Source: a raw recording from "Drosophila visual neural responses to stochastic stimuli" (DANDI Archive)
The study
The authors manipulate ion channel expression in single cell types of the Drosophila motion-detection circuit and ask how the timing of excitatory and inhibitory inputs sets the speed tuning of motion detection. T4 cells respond to moving light edges; Mi1 is one of their excitatory inputs.

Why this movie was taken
It is one of many recordings collected to measure responses of circuit neurons to visual stimuli, with and without channel manipulation. This is a control female fly, no manipulation listed (Mi1_GC6f). Mi1 neurons in the optic lobe of the living fly carry GCaMP6f (brighter when calcium rises), imaged by two-photon microscopy (930 nm). One grey panel shows fluorescence. The excerpt is raw frames 6155-6934 of 11576, four averaged per movie frame: 195 frames, about 0.31 s apart, 0-59.69 s, using the stated 13 Hz (the series header says 3 Hz, taken as an error). Averaging hides faster changes. The session used visual stimuli, but what was shown in this clip and when is not stored. Stored frames appear already motion-corrected, so black margins or jumps may remain; bleaching is uncorrected. Stripes or uniform flicker are probably stray stimulus light. Contrast is fixed; smoothing 1 px; scale unknown; orientation may be rotated or mirrored. The clip was not chosen for its content and may be uneventful.

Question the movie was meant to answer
Does calcium in Mi1 neurons of a control fly change during a visual-stimulus session, and if so where and with what time course?

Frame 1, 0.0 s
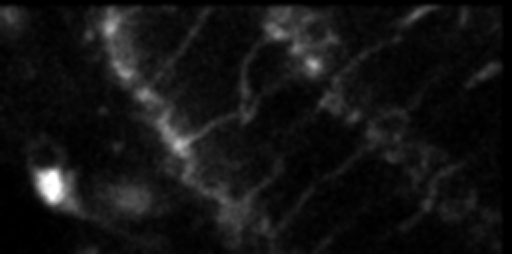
Mi1 neurons relay brightness increases to the fly's motion detectors, one cell per visual column. From other work, each Mi1 has a cell body in the outer rim of the medulla, a neurite crossing its layers, and arbors mainly in layers M1, M5 and M9-10. The lamina neuron L1 releases glutamate, which inhibits Mi1. When light rises, L1 releases less, so Mi1 depolarizes, calcium enters and acetylcholine excites T4 dendrites in M10. This inhibition depends on the chloride channel GluClα, but losing it in Mi1's class of L1 targets alone leaves their responses, and GABA receptors contribute, so L1 is not the only route [PMC6845231]. The time course of this signal helps set T4's speed tuning, and this unmanipulated fly provides the reference.

Here GCaMP6f fills two roughly parallel arbor bands joined by thin neurites, fitting repeated columns cut obliquely. The cell bodies beside the nearer band suggest that this side is distal, so the bands are probably M1 and M5, with the segments beyond the second band heading toward M9-10; that assignment is tentative.

Baseline signal is uneven: the nearer band and a few spots in the farther one are strongest, while the second band fades along its length. One soma is very bright, possibly from high expression or high resting calcium. A single frame cannot separate calcium from expression or focal depth, so the cells' activity is still unknown.

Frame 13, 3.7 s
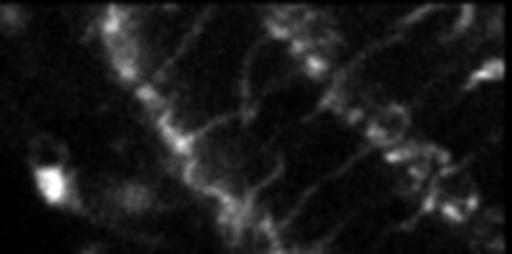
Calcium is now rising in a group of neighbouring Mi1 cells. The arbors at the formerly dim end of the farther band, probably M5, stay faint until about 2.5 s, brighten clearly by 3.1 s and are brighter still at 3.7 s. The segment beyond them, possibly heading to M9-10, rises with them, while the nearer band gains less, mostly toward its corresponding end. The opposite end of the farther band changes little, so the activity is restricted to some columns.

The arbors keep their positions and the dark background stays dark, arguing against movement or stray light. A local brightness increase probably released these columns from L1's glutamatergic inhibition, letting depolarization open calcium channels in the arbors, but the stimulus is unknown. The bright soma shows no matching rise, though it may be too close to saturation to reveal one. The dimness of this stretch at the start therefore partly reflected low calcium, rather than just weak expression or poor focus.

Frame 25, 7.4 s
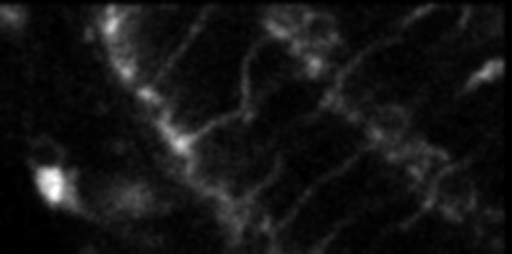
Mi1 calcium stays high for about two seconds, interrupted by one brief dip, and then collapses in steps. The far M5 arbors are strongest around 4.0-4.6 s and again at 5.5 s; between those peaks, at 5.2 s, both bands and the segment beyond M5 dim sharply together for a single 0.3 s step. From 5.8 s all decline unevenly, and by 7.4 s the far M5 arbors have lost most of their gain, though they are still above their starting level, and the segment beyond them is still about twice as bright as at first. The probable M1 band gains about half or more over its baseline along much of its length and then dims, so the activity was wider than I described, though the relative rise is still strongest in the same M5 stretch.

The bright soma does not change during the dip at 5.2 s, so a short fall in calcium is more likely than a general loss of signal; light may have dropped briefly for all these columns. L1's glutamatergic inhibition then probably returned, closing voltage-gated calcium channels while pumps cleared calcium. GCaMP6f usually decays within several hundred milliseconds, so a fall of two seconds or more suggests that input waned gradually or calcium cleared slowly.

The connecting neurites keep their shape as the arbors fade, which argues against lost focus. The steady soma is consistent with signalling concentrated in the arbors, or with saturation.

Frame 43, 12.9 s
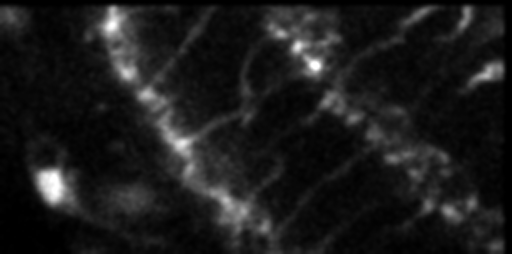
Mi1 calcium falls to a low level and then rises across many columns. Both arbor bands dim further until about 10-11 s. At 11.1-11.4 s one strong spot flares at the formerly steady end of the probable M5 band and part of M1 brightens slightly, while the far M5 arbors stay low; by 12.0 s these gains are gone. Between 12.6 and 12.9 s both bands brighten along most of their length, as do the segments beyond M5. Unlike the first response, this one appears within a single 0.3 s step and strongly includes the spot's end of M5. Probable M1 reaches about the same level as before, while the far M5 arbors rise less.

The likely cause is a wider, more abrupt brightness increase that reduces L1's glutamatergic inhibition of many Mi1 cells together, with calcium entering mainly at arbors. The recovery also shows that bleaching does not explain the earlier dimming.

Some neurites look thinner or drop out at 11.1 and 12.9 s, and the bright soma gains about 13% with the rise, so a slight focal shift may add to the change. A shift alone would less easily double the signal in both bands and the segments beyond.

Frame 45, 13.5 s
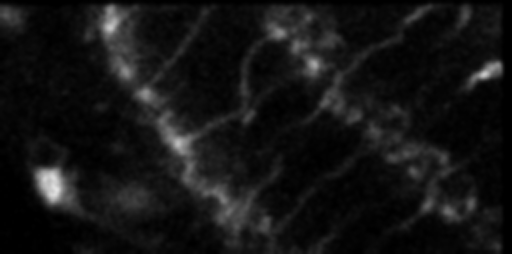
Mi1 calcium drops from its peak within about 0.6 s, but most columns keep part of the rise. The strong spot in the probable M5 band is still bright at 13.2 s and has lost about 40% by 13.5 s, back near its earlier level. The far M5 arbors and probable M1 lose only about a quarter and stay well above where they were at 12.6 s. Among the segments beyond M5, one near the spot's end of the band returns to its earlier level, while another stays bright.

A quick fall to a remaining raised level fits how Mi1 usually answers a light step: in other flies its calcium peaks and then settles to a plateau within 2 s [PMC6845231], and GABAergic feedback from C2 neurons limits that peak [PMC13211874]. A brief drop in light that partly restores L1's glutamatergic inhibition would look similar, and the spot's fuller loss suggests that not all columns share the plateau.

Some connecting neurites become clearer as the arbors dim, and the bright soma loses about 16%, so the focal plane probably shifted as well. That shift may exaggerate both this drop and the preceding rise.

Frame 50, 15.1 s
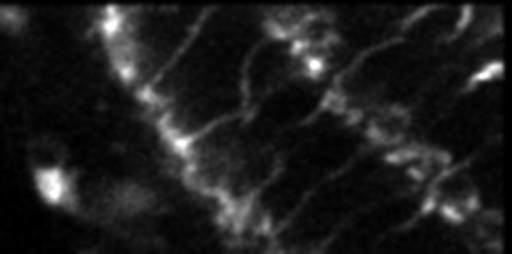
Mi1 calcium holds at an intermediate level for about a second and then surges again across many columns. From 13.8 to 14.5 s the far M5 arbors, most of probable M1 and one segment beyond M5 remain clearly above their resting level, while the strong M5 spot is back near rest. The arbors brighten at 14.8 s and jump by 15.1 s, with the same spot among the strongest. The segments beyond M5 rise with them, so the signal probably spans each cell's input and output layers. This second peak therefore builds on a response that had not ended.

The arbors keep nearly the same outlines between 14.8 and 15.1 s, and the bright soma gains only about 5%, making focal shift a weaker explanation here and restoring some confidence in broad recruitment. A shared brightness increase probably relieved L1's glutamatergic inhibition further, letting calcium enter within a few hundred milliseconds. Recurrence about two seconds after the last peak hints at repeated stimulation, but the stimulus is unrecorded.

Several neurites between the bands gain little, and a faint, unsaturated soma beside the bright one stays steady, supporting calcium entry mainly in arbors rather than saturation hiding a large somatic rise.

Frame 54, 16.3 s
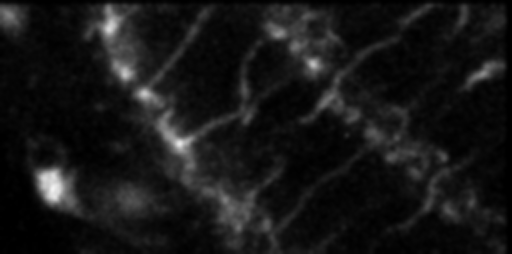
Mi1 calcium is falling again, ending the third rise, but more gradually than the abrupt drop at 13.5 s. The probable M5 arbors stay bright at 15.4 s, weaken by 15.7 s, roughly hold at 16.0 s and fall most clearly by 16.3 s. The far M5 stretch that led the first response loses the most, and the bright segment beyond it drops at the same final step. Probable M1 dims less, keeping a strong spot where a neurite joins it, perhaps because its baseline is higher.

The far M5 arbors keep their loops and lobes while dimming, and the trunk crossing them remains distinct, so falling calcium explains this better than a focal shift. Probably L1's inhibition returned and reduced calcium entry while pumps cleared the rest. Because GCaMP6f itself usually decays faster than this, some entry likely continued until about 16.0 s. The faint soma again barely changes.

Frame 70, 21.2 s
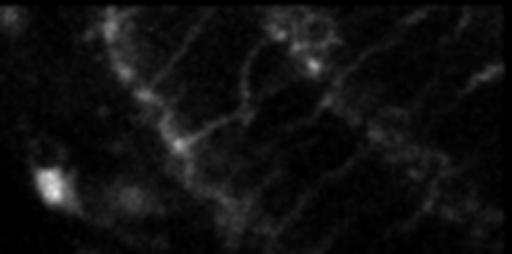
Mi1 calcium surges once more across many columns for a fraction of a second and then drains to a low level. After a partial fall by 17.2 s, both bands and the segments beyond M5 jump at 17.5 s: the arbors of the far M5 ring rise to about three times their level 0.3 s earlier, and probable M1 gains about 40%. By 17.8 s most of that gain is gone in far M5, and by 18.2 s those arbors are near rest. The M1 band and the bright segment beyond M5 come down more slowly, over about two to three seconds. The strong M5 spot keeps flickering, with another clear rise at 20.6 s while the far arbors stay low.

The short shared surge probably reports a brief brightness increase that lifted L1's glutamatergic inhibition from many columns, and its decay in far M5 is about as fast as GCaMP6f usually allows, so calcium entry there stopped abruptly. In M1 and the segment the tail outlasts the indicator, so entry probably tapered or calcium cleared slowly. The spot's separate timing suggests its own input.

The bright soma gains about 12% at 17.5 s and several neurites later fade, so a slight focal shift may contribute, but it cannot account for a threefold change in far M5.

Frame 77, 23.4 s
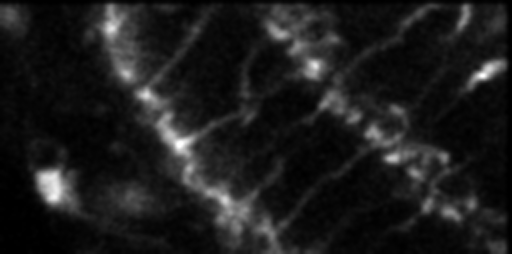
Mi1 calcium rises across many columns again after about five seconds near its low level, but the columns do not all rise together. The strong M5 spot is bright at 21.8-22.5 s, while the far M5 arbors stay dim. The spot has faded by 22.8 s, just before the far arbors and the segment beyond M5 climb at 23.1 s. By 23.4 s both surge, and probable M1 joins along most of its length.

The far arbors, segment and M1 probably share one brightness increase that relieves L1's glutamatergic inhibition and opens calcium channels. The spot had already flickered at 20.6 s without them, so its early brightening is more likely its own activity than the first step of an ordered sequence. M1's slightly later rise may only reflect its higher baseline masking small early gains. One curved neurite dims slightly as the arbors brighten, so a small focal shift is possible, but both somata stay steady and the arbors keep their layout.

Wide rises have now begun near 3, 13 and 23 s, each followed by roughly five raised seconds and then a low period. An interval of about 10 s suggests a slow, repeated stimulus, with the shorter peaks riding on it, although three cycles are still few.

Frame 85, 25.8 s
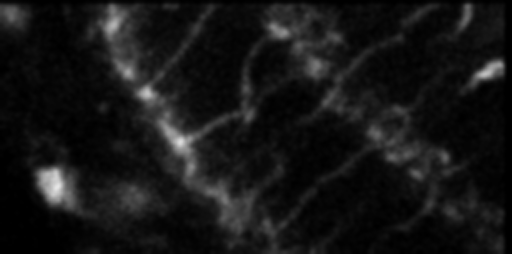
Mi1 calcium peaks and then falls in one shared step, ending the strongest part of this response. Probable M1, the strong spot and the far M5 ring all peak around 23.7-24.3 s; the ring's arbors are already weakening by 24.6 s, while the M1 junction, the arbors beside the midway ring and the segment beyond M5 hold on. At 24.9 s both bands, the spot and the segment drop together by about a quarter to a third. The M1 junction partly recovers by 25.5 s, and by 25.8 s the far M5 ring is faint again, while M1 and the segment beyond M5 stay above their resting levels.

The nearly common peak and the common drop suggest that these columns mostly follow one brightness signal, with L1's glutamatergic inhibition returning to all of them at about 24.9 s. The ring's earlier weakening suggests either a slightly different local signal or faster settling after its peak; L1 contacts Mi1 in both M1 and M5, so the layers themselves need not differ in timing.

The bright soma also dims about 10% at 24.9 s and some neurites sharpen as the arbors fade, so a small focal shift may exaggerate the drop.

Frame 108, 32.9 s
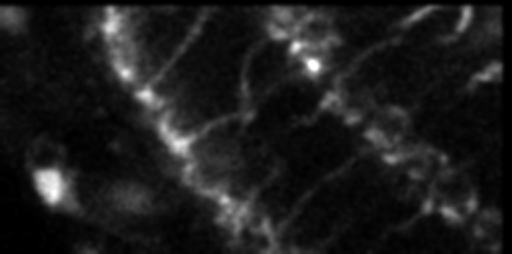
Mi1 calcium makes a brief, broad rebound, drains for a few seconds, then rises widely again. At 26.8 s both bands, the strong M5 spot and the segments beyond M5 brighten together; the far M5 ring more than doubles, and the outermost M5 arbors, dim until now, appear weakly. By 27.4 s the far M5 arbors are near rest, while probable M1 and its junction stay raised until about 28.5-29 s and are lower by 30.5 s. The spot does not join the quiet period: it brightens and dims repeatedly from 29.5 s onward.

Between 32.6 and 32.9 s M1, including its weakened end, and most of M5 rise together. This onset comes about 10 s after the previous one, fitting a slow repeated brightness increase that lifts L1's glutamatergic inhibition from many columns. The spot's flicker before it again looks like separate activity rather than a fixed lead.

The bright segment beyond M5 gains little at 32.9 s, so it may belong to other columns than the far arbors. The bright soma gains only a few percent, but a faint ring-shaped soma beside it, probably with its nucleus excluding GCaMP6f, has become clearer; a small focal shift may contribute.

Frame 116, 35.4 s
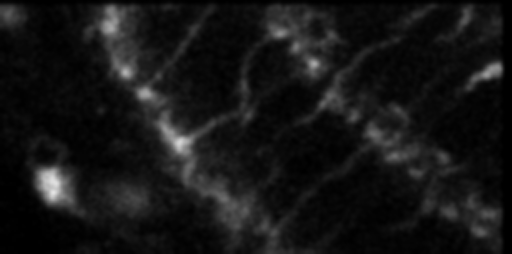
Mi1 calcium partly subsides while the set of active columns shifts. The far M5 ring nearest the outer end is brightest at 33.2 s and falls through 35.1 s. The outermost M5 arbors just beyond it do the opposite: dim through the earlier wide responses, they climb from 33.8 s and stay raised through 35.4 s. The arbors around the midway ring and the weakened end of M1 hold until about 34.5 s. The strong spot dips at 33.2 s, recovers by 34.2-34.5 s and drops sharply by 35.1 s, when M1 and the midway ring also lose signal, but M1 and the midway arbors remain above rest.

Neighbouring columns in the same layer changing in opposite directions suggest local brightness signals on top of a shared one, each relieving or restoring L1's glutamatergic inhibition in its own column. The spot's quick final drop suggests calcium entry there stopped abruptly.

Of the segments beyond M5, the bright one that was slow at 32.9 s gains by 33.5 s, while another slowly dims, consistent with different columns. Neurites near M5 sharpen at 35.4 s, so a small focal shift may contribute, but it would less easily raise one set of arbors while its neighbours fade. The somata change little.

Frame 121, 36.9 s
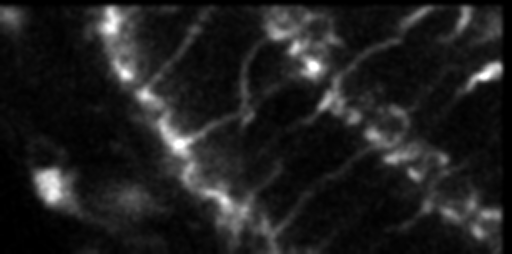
Mi1 calcium rises again across many columns, mostly in one step, within a response that had not ended. After a partial gain at 35.7 s, probable M1 and the strong M5 spot stay lower until 36.6 s, then jump at 36.9 s. M1 brightens from its junction through the weakened end, and the far M5 arbors gain about as much in proportion in the same step. A shared brightness increase could lift L1's glutamatergic inhibition from these columns together, admitting calcium within about 0.3 s.

The outermost M5 arbors are already bright from 35.7 s and gain less at 36.9 s, so that end still runs on its own schedule. One bright segment beyond M5 also rises by 36.0-36.3 s and stays high, consistent with its belonging to a different column. The spot no longer leads the far arbors.

The bright soma gains about 11% in the same step, the ring-shaped one fades and the weakened M1 end sharpens into a thin strand, so a slight focal shift probably exaggerates M1's gain. The simultaneous rise of about half in M5 still favours calcium.

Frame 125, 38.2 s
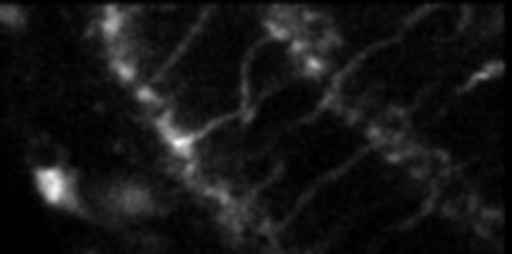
Mi1 calcium drains in two phases: a partial decline over about 0.9 s, then a steep, nearly shared drop. The trunk's branch point in probable M5 and the weakened end of M1 lose signal by 37.2-37.5 s, and the farthest M5 arbors fade through 37.8 s. Between 37.8 and 38.2 s the remaining far M5 arbors, the strong M5 spot and the bright segment beyond M5 all fall together, while the M1 junction again holds on longest.

Calcium entry probably tapered first, as L1's glutamatergic inhibition returned unevenly or the cells adapted, and then a shared brightness decrease cut it off across columns, leaving pumps to clear the rest. That segment rose before the M5 arbors but now falls with them, so its separate timing is not consistent.

The ring-like M5 arbor and the trunks keep their paths while the arbors dim, and both the bright and faint somata stay steady, so falling calcium explains most of the drop, though a small focal shift cannot be excluded.

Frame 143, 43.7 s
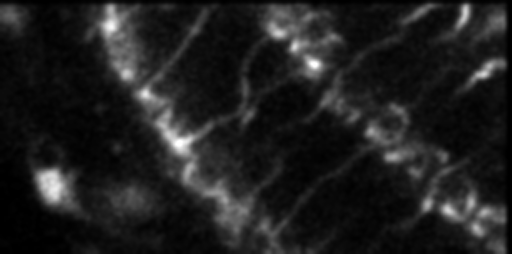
Mi1 calcium stays low in most columns for about five seconds, with local exceptions, and then surges widely. The outermost M5 arbors brighten by 40.3-40.9 s and remain raised through 42.8 s, while their immediate neighbours, including the ring-like arbor, stay dim. The segments beyond M5 also brighten for a moment around 41.8-42.2 s. These columns probably receive their own brightness signals while the rest are quiet.

Between 42.8 and 43.7 s the ring-like arbors, the strong M5 spot, M1 along most of its length and the segments beyond M5 all rise. A shared brightness increase probably lifts L1's glutamatergic inhibition from many columns, so calcium enters within a second. It comes about 10 s after the wide rise at 32.9 s, continuing the slow repetition, and the outermost arbors, already active, add to it rather than setting its timing. The rings now stand out, perhaps because each Mi1's branches run around its column's edge.

The curved neurite between the bands dims as the arbors brighten, so a slight focal shift may sharpen the rings. The somata show no matching rise, and the earlier isolated activity favours calcium.

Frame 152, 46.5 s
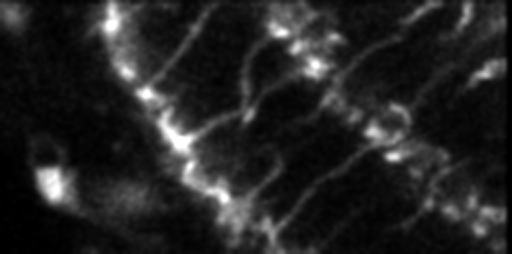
Mi1 calcium stays high through this wide response while the balance between columns shifts. The ring-like M5 arbor nearest the outermost end and the strong spot fade from 43.7 s, the ring to about half by 44.9 s, but probable M1, the midway ring and the outermost arbors hold near their raised level. From 45.2 s, M1 climbs in steps, from its junction through the weakened end, to one of its highest levels so far by 46.5 s. The midway ring surges with it at 46.2 s, while the first ring recovers only part of its loss. The two rings therefore probably belong to separately driven columns, although they rose together at 43.7 s.

The gradual climb over about a second suggests that L1's glutamatergic inhibition lifts progressively or that calcium accumulates as entry outpaces clearance. Because M1 never returned to rest, this peak is a second phase of one response rather than a new one.

Neurites and the ring-shaped soma also sharpen, and the bright soma gains slightly, so a focal shift probably exaggerates M1's gain. The still-low first ring, and the segments beyond M5, which gain less than M1 or the midway ring, argue against focus alone.

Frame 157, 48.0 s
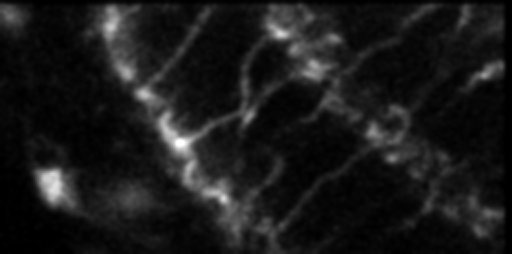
Mi1 calcium drains from the wide response in two steps, with a brief rebound between them. Probable M1, the midway ring and the strong M5 spot hold through 46.8 s, then weaken by 47.1-47.4 s. The outermost M5 arbors and the bright segment beyond M5, already dimmer at 47.1 s, recover at 47.4 s while M1 is still falling. M1's junction and weakened end rejoin by 47.7 s, and then nearly all the arbors fall by 48.0 s, the junction again keeping the most signal.

L1's glutamatergic inhibition probably returned, eased briefly at slightly different times in different columns, and then returned to most of them together. The last drop, within about 0.3 s, fits GCaMP6f's usual decay after calcium entry stops abruptly.

The neurites between the bands keep their paths and the bright soma stays steady, which favours falling calcium, but the ring-shaped soma and one long trunk also fade, so a small focal shift may contribute.

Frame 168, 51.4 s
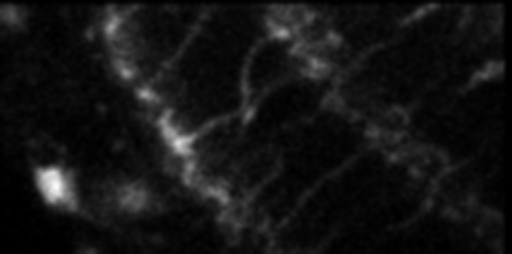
Mi1 calcium drains slowly to a low level over about three seconds, with two small rebounds on the way. The midway M5 ring and much of probable M1 keep dimming by 48.6 s, and at 48.9 s both bands and the strong spot briefly regain a little. At 49.8 s a more local gain follows: the bright segment beyond M5 and the arbors just outside the midway ring brighten, while M1 barely changes. Those arbors and the segment have fallen by 50.8 s and are dimmer still by 51.4 s. The outermost M5 arbors, active through the previous wide responses, weaken but remain visible until 49.8 s, then nearly vanish into the background.

A weak brightness signal probably reached a few columns, briefly easing L1's glutamatergic inhibition. Elsewhere, calcium entry probably tapered, since the decline far outlasts GCaMP6f's usual decay. The M1 junction again keeps the most signal, more likely from higher baseline calcium or dense, indicator-filled neurite than from a later response.

The bright soma stays steady, but the faint soma beside it becomes more compact and several neurites fade by 51.4 s, so a small focal shift may exaggerate the final dimming.

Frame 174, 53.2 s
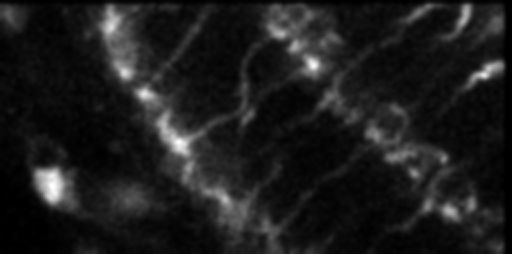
Mi1 calcium surges again, recruiting columns over about 0.6 s. The strong M5 spot brightens first, at 52.6 s, with part of M1, and the M5 ring nearest the outer end follows at 52.9 s. The midway ring, the arbors beside it and the bright segment beyond M5 then jump together at 53.2 s, when M1 also gains over its higher baseline. The outermost M5 arbors, active in the two previous wide responses, stay dim this time. The spot and the outer ring lie on opposite sides of the midway ring, so activity did not simply sweep along the band.

A shared brightness increase, again about 10 s after the previous wide rise, probably relieves L1's glutamatergic inhibition and admits calcium within about 0.3 s in most columns, with local signals advancing a few of them. The outermost column's silence shows that it follows a different input, or has moved out of focus at the edge of the imaged field.

The ring-shaped soma clears from 52.0 s, when a curved segment beyond M5 also emerges, so a small focal shift may explain that segment's first appearance. Both changes precede the main M5 jump, and the bright soma stays steady, so rising calcium better explains the jump, though refocusing may still sharpen the rings.

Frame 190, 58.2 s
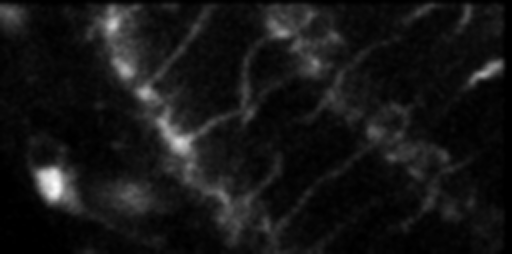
Mi1 calcium stays raised for about four seconds, dips twice, and then drains from nearly all the arbors. Both bands dim briefly at 53.8 s and recover by 54.2 s. The M5 ring nearest the outer end is strongest at 55.1 s and fades by 55.7 s, when the strong M5 spot also weakens. From 56.0 to 56.9 s M1, the spot, the arbors beside the midway ring and the segment beyond M5 regain or exceed their earlier signal, but the outer ring recovers only partly. Between 57.2 and 57.5 s nearly all of them fall together, and by 58.2 s they are low; M1 dims less, its junction again keeping the most signal. The outermost M5 arbors stay near rest throughout.

L1's glutamatergic inhibition probably returned and eased several times within this response, more in some columns than others, and then cut calcium entry broadly. The outer ring's weaker last peak could reflect less brightening there or adaptation. The outermost arbors' silence, after strong activity earlier, suggests that their own input has ceased, unless they left the focal plane.

At 58.2 s the trunks remain distinct, the midway ring keeps its outline and the bright soma is steady, so falling calcium explains this drop better than defocus or bleaching.

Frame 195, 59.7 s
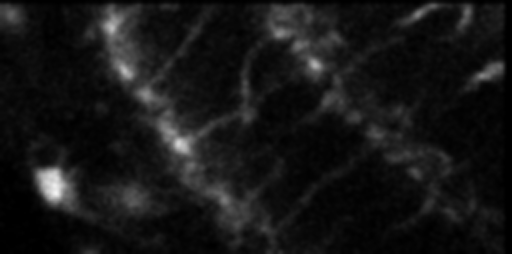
Mi1 calcium stays low in most columns for the last 1.5 s, with no new wide response. The strong M5 spot gains slightly by 58.8-59.1 s, dips at 59.4 s and is still visible at 59.7 s, a change too small to call a response. Probably L1's glutamatergic inhibition persists, holding calcium entry near its resting rate. The midway ring loses its outline by 59.7 s, but the trunks and curved neurite beside it also fade while a curved segment beyond M5 sharpens, so a small focal shift explains this at least as well as falling calcium. The bright soma stays steady.

Over the minute, calcium in these control Mi1 arbors rose widely six times, about 10 s apart, staying raised for roughly 5 s and low for roughly 5 s each time. Shorter peaks rode on each raised period, with rises of about 0.3-1 s and falls from 0.3 s to about 3 s. The relative change was strongest in probable M5, while the strong spot and the outermost arbors followed their own timing. The regularity suggests slow alternation of light and dark, but without the stimulus record these times cannot separate the cells' own kinetics from the light's time course.

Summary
Mi1 neurons pass brightness increases to T4 motion detectors. From other work, light reduces glutamate release from L1, lifting its inhibition of Mi1, with GABA receptors also contributing [PMC6845231]; Mi1 then depolarizes, calcium enters its arbors and acetylcholine excites T4. Here, calcium in two arbor bands, tentatively M1 and M5, rose widely six times, starting near 3, 12.9, 23.1, 32.9, 43.1 and 52.9 s. Each response stayed raised for about 5 s and was followed by about 5 s of low signal, a cycle of about 10 s. Within responses, shorter peaks and dips of 0.3-1 s were often shared by both bands, such as the dip at 5.2 s and the surge at 17.5 s. Some arbors departed from the cycle: the strong M5 spot flickered on its own schedule, and the outermost M5 arbors were strongly active only from about 34 to 50 s, including 40-43 s when most others were low. The somata showed no clear matching rises. Arbors ended slightly brighter than they began, so bleaching explains little of the change. Small focal shifts probably exaggerated some of it, especially where neurites sharpened or faded.

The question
The movie answers this partly. Calcium does change: M5 and M1 arbors and segments beyond M5 are brighter at 15.1 s than at 0.0 or 59.7 s. Averaged over the six responses, far M5 arbors are about two to nearly three times as bright as in the low periods, most of M1 about 1.3-1.8 times, and the somata only about 5% brighter. The time course is a 10 s cycle with faster peaks riding on it; rises take 0.3-1 s and falls 0.3 s to about 3 s. A cell-free patch among the cell bodies does not follow the cycle and the arbors keep their outlines at 14.8-15.1 s, so neither stray light nor movement accounts for it. What remains unanswered is whether light drove each change and how fast Mi1 itself responds, because stimulus timing is missing and averaging hides faster kinetics.

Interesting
1. Neighbouring M5 arbors act separately. The ring nearest the outermost end stands out at 15.1 s, the midway ring at 46.5 s, and the outermost arbors at 41 s, though they are silent from 53 s. They could be different columns with separate receptive fields. I am fairly confident they differ in activity, less so about columns, given focal shifts and the outermost arbors' position at the field's edge. Test: map receptive fields with time-locked noise while imaging a volume.

2. The somata stay steady while arbors surge. Calcium entry may be confined to arbors, with little voltage or calcium reaching the soma. Confidence is moderate: the bright soma's core saturates, the faint one does not, but neither is traced to these arbors. Test: trace single cells and image soma and arbor together with calcium and voltage indicators.

3. The 10 s cycle looks like slow alternation of light and dark. In other flies, Mi1 answers a 5 s flash with a peak that settles to a plateau within 2 s [PMC6845231]; the raised periods last about that long, but the extra peaks suggest further stimulus changes. The cycle is clear here, and weaker components near 10 s appear in another recording from this fly and in one other control, but its cause is a guess. Test: align the responses to the stimulus log, and compare light steps and ramps with and without L1 output.

